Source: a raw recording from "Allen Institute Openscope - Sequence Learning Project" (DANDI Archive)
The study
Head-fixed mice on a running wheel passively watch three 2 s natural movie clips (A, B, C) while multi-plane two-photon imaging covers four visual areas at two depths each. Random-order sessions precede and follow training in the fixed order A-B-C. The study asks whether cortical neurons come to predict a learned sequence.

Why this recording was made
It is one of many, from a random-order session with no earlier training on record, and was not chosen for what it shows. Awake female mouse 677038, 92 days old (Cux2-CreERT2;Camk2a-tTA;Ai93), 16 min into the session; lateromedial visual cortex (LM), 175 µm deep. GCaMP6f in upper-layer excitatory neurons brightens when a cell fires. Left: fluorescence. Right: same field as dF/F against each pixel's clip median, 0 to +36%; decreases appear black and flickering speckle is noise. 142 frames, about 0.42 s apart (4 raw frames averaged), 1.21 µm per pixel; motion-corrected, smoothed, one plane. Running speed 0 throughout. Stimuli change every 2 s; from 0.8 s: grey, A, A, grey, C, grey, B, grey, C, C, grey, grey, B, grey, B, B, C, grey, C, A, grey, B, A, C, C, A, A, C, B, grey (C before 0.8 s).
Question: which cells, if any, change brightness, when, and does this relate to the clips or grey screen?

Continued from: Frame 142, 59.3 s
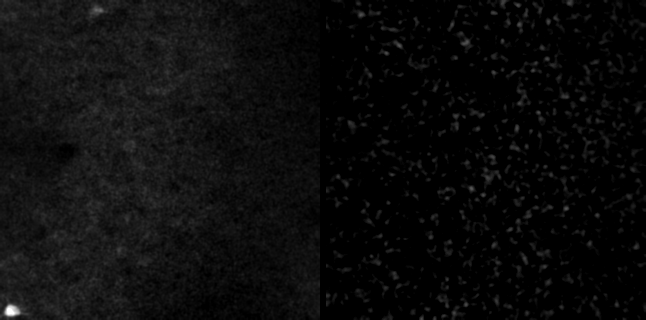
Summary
Layer 2/3 excitatory neurons in LM fire sparsely: for most of the movie only a few somata are raised at once. Each burst lets calcium in, GCaMP6f brightens, and the signal usually fades within about a second as calcium is cleared. With running speed 0 throughout, locomotion cannot explain the changes.

Each clip recruited its own small, recurring set of cells in order. In B, one ring soma fired about 0.5–1.3 s in at all six showings. A second fired late in four (14.3, 26.5, 30.3, 32.4 s) and weakly in the other two. In A, a central soma fired about 1 s in at most showings (5.9, 39.9, 53.8 s), with others at 1.0–1.4 s (4.2, 45.8–46.2, 52.1 s). In C, one ring soma fired about 1 s in (9.7, 17.7, 19.8, 37.8, 47.9, 55.9 s) and another near the end (10.5, 18.5, 20.6, 38.7, 56.7 s). Grey was mostly quiet, but a soma fired in mid-grey at 22.3–22.7 s.

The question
Yes, for a minority of cells. The clearest is the early B soma: six of six showings and never clearly up in A, C or grey. The mid-C ring soma was clear in six of eight full showings of C, faint in the other two, and silent elsewhere. At least five cells rose almost only in A, in four to six of six showings, often with very different sizes. Other cells crossed clips: the small corner soma fired mainly in A but also weakly late in C. Cells fired at fixed points rather than at every scene onset, so they probably follow particular passages. No soma reliably responded to grey, which was usually silent (59.3 s) with exceptions at 2.5, 21.9, 22.3–22.7 and 23.5–24.0 s. The cells were picked from one minute of data, so this suggests selectivity but needs held-out trials. Prediction is not tested.

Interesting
1. Timing within a clip repeats better than response size. The late B cell, the C cells and the A cells range from strong to faint, while the early B soma fires again in the back-to-back B (31.5–31.9 s) with no obvious adaptation. In V1, too, natural-movie responses are brief episodes with stable timing and variable gain across weeks (PMC8397750). I am confident of the repeats, but not of peak sizes, given the display ceiling. Traces from many trials, receptive-field mapping, and clips played reversed or shifted would test this.

2. Haze follows the clips: about 2–3% up at 0.4–1.6 s into B, back by its end, and lowest late in A. It is patchy, larger where the tissue is brighter, and also rises in unchanging grey (2.1 s), without a clear loss of sharpness. That favours shared activity in dendrites and axons, which in V1 respond more reliably than somata (PMC5519560), over focus; some screen light cannot be excluded. Recording with the laser off or the screen shielded would separate these.

3. The edge soma is bright and steady throughout, with dF/F never above about 9%. It may hold excess indicator or sustained calcium, perhaps as an unhealthy cell, but detector saturation could hide changes. I am unsure. Lower gain, a check for indicator in its nucleus, and imaging across days would help.

